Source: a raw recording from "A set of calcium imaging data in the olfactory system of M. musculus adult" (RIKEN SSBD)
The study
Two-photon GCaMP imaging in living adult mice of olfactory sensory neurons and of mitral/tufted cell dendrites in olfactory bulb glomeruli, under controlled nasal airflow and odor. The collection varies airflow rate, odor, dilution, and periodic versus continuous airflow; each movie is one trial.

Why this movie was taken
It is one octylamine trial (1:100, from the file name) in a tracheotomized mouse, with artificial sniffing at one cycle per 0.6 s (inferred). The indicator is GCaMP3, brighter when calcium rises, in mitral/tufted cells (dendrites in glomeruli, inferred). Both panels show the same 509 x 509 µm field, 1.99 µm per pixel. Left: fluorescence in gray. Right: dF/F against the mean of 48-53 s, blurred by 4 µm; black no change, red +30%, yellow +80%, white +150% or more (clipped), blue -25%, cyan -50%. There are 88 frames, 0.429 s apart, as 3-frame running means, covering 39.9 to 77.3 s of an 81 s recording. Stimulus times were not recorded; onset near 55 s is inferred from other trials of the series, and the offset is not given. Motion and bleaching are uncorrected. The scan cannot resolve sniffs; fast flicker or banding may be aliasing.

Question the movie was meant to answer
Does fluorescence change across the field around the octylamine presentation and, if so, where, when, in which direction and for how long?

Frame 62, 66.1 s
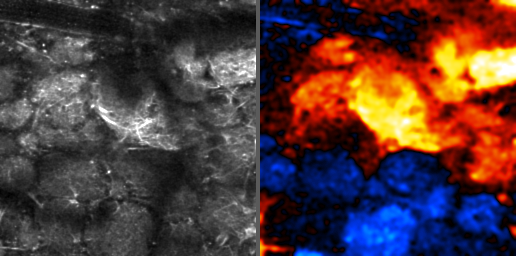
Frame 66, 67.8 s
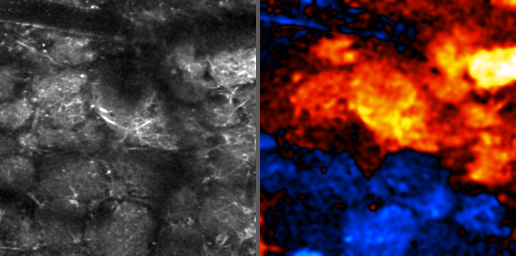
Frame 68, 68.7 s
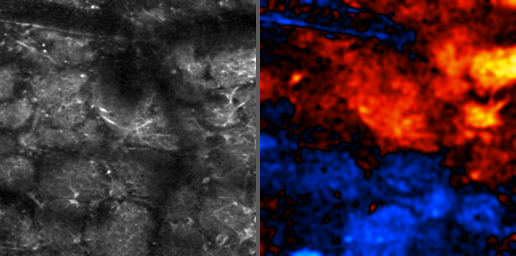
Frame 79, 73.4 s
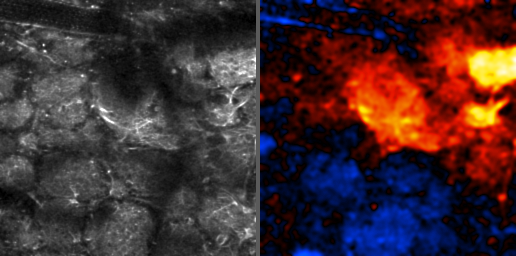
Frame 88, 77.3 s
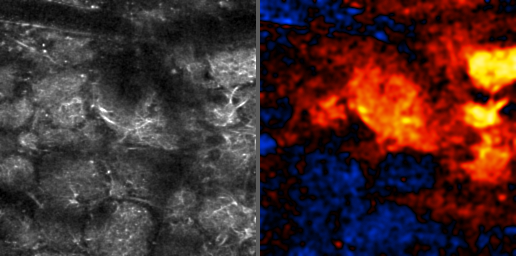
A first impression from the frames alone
A small branching compartment starts about 8 s late, climbs through the general fall and then holds a plateau. Seen: calcium starts to climb near 63 s, passes about 50-60% at 67.8-68.7 s while nearly every other excited glomerulus falls, reaches about 90% at 71.7 s and stays high to 77.3 s. Its forked outline sharpens in both panels, so it looks like a few in-focus dendrites rather than a filled round tuft. Established: mitral/tufted cells differ in latency and can fire persistently, and glutamate input can facilitate in some glomeruli. Inference: a slow, high-threshold or lingering receptor input, or one or two cells entering a self-sustained state. Because the rise precedes the fall of the others, release at odor offset cannot have started it.

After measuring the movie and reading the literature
A late, lasting calcium rise in branching dendrites
In one trial in a mouse olfactory bulb, a cluster of nerve-cell branches about 70 µm across barely responded for about 8 s after the inferred start of a smell, then slowly brightened and, alone among 10 regions still active, kept rising when the others fell.

Untested first: no repeat, blank trial, pulse-length series, glutamate signal or z-stack was available, so cause and repeatability are unknown. Everything below is one compartment in one trial.

The bulb's output neurons gather receptor input in glomeruli. Here most responding glomeruli brighten at about 55.4 s and the active ones fall at 67.4-68.7 s, presumably odor onset and offset, although neither was logged. Between two strongly responding glomeruli at the right margin lies a small tuft with two thick forked processes, faintly visible before the odor.

The first reader's description holds. The tuft gives a small early bump, drops back, and starts to climb near 63 s (limits 62.0-64.2 s). Fits to every third frame give the same answer, so running averages did not create it. About half the surround-corrected rise is complete at 67.4 s. Of 10 regions still active then, 9 fall and only this one rises. Of 455 excited tiles, 11 rise both late in the odor and across the fall, and all 11 lie in this compartment. The signal peaks at dF/F 0.91 at 71.7 s and stays near 0.8 to the end of the excerpt at 77.3 s; how it ends is not seen.

Several measurements go against a special reading. Three of 14 regions climb late in the odor, so slow build-up itself is not unique. The upper-margin glomerulus re-rises at 69-72 s and keeps a plateau, and the lower-margin one re-rises later. Six tiles outside the tuft's surroundings also gain across the fall. The apparent doubling of slope at offset came largely from subtracting a surround; the unsubtracted slopes (0.074 and 0.097/s) do not differ clearly, and I withdraw it. Structural correlation drops most at the upper vessel and less beside the tuft, so a focus contribution is not excluded.

The reader's argument that offset release cannot have started the rise is sound. It does not exclude a part for release later, nor for slow adaptation of neighbors earlier. The best account is slowly recruited excitation that decays slowly (about 55%, inferred). A self-sustained state is possible but not needed. The tuft precedes its processes by roughly 1.5 s; this survives frame subsampling but is a single event.

The nearest opened paper, PMC4219419, reports slowly rising and persistent mitral cell responses to 15 s odors and occasional off-responses; PMC8059884 reports facilitating glutamate drive on MT dendrites. What remains is a vivid dendritic example with long latency and a rise through the common fall: a new case of a known kind. Logged repeats with varied pulse length would show whether it is tied to onset or offset.

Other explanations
(a) Release from lateral inhibition. For: early dip while neighbors peak; continued rise as they fall; upper-margin re-rise. Against: the lower-margin neighbor has mostly declined by 64 s (1.11 to 0.37) and is flat while the compartment climbs; no significant acceleration at the fall. Inhibition was not measured. About 20% as the main cause.
(b) Self-sustained plateau in one or a few cells. For: level signal for over 5 s; body leads branches. Against: the upper-margin and central glomeruli also hold post-odor plateaus; fluctuations of body and branches within the plateau correlate weakly (0.15-0.55). Cell number is untested. About 10%.
(c) Focus or z-shift. For: structural correlation falls during the same period, most at the upper vessel. Against: branches visible beforehand, nearby structure changes less, rise confined to one outline. Needs a z-stack. About 7%.
(d) Spill-over. Against: neighbors fall while it rises, and raw and ring-subtracted onsets agree. About 1%.
(e) Slow delivery or desorption of octylamine. Not separable without an odor log; simple lingering odor everywhere is opposed by 9 of 10 active regions falling at once. About 7%.

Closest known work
NEAREST, opened in passages: PMC4219419. Mitral cells under 15 s odors show slow rise and slow decay, persistent increases and occasional off-responses; no off-responses in almost 1000 eTC-odor pairs. Same: similar odor length, build-up over seconds. Different: cell bodies. Left as new: one dendritic compartment that starts about 8 s late and rises through the common fall.
PMC8059884 (opened in passages): glutamate imaging on MT dendrites with facilitating slow rises and prolonged increases decaying slowly after offset; MT calcium follows. Different: 2-4 s odors; no comparable latency in the passages read.
PMC3578271 (opened in passages): juxtaglomerular OFF cells whose latency tracks odor duration. Different: they start at offset and are transient.
PMC3610170 (opened in passages): apparent offset responses through sniff bursts in awake mice; here sniffing is artificial.
PMC8578712 and PMC4585128: abstract openings only.
Patterson, Lagier and Carleton 2013 (post-odor afterimage) is from memory; the search did not return it.

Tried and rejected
Rejected as causes: lateral drift, saturation, repeated frames, spill-over. 3-frame averaging: rejected; it spans about 1.3 s, and fits to every third frame keep the 63 s onset and the body-to-branch lag. Excerpting: the film ends at 77.3 s of 81 s, so the plateau's end is unseen. dF/F scaling: a fixed 48-53 s baseline cannot create a late rise, but amplitudes depend on detector offset and my approximate color look-up. Focus: partly tested, not excluded. Withdrawn: offset acceleration, because surround subtraction inflated it, and a clear re-rise of the center. One-cell origin: undecided. The lag appears in 3 of 3 frame subsets but in one event only, and the body may contain other dendrites.

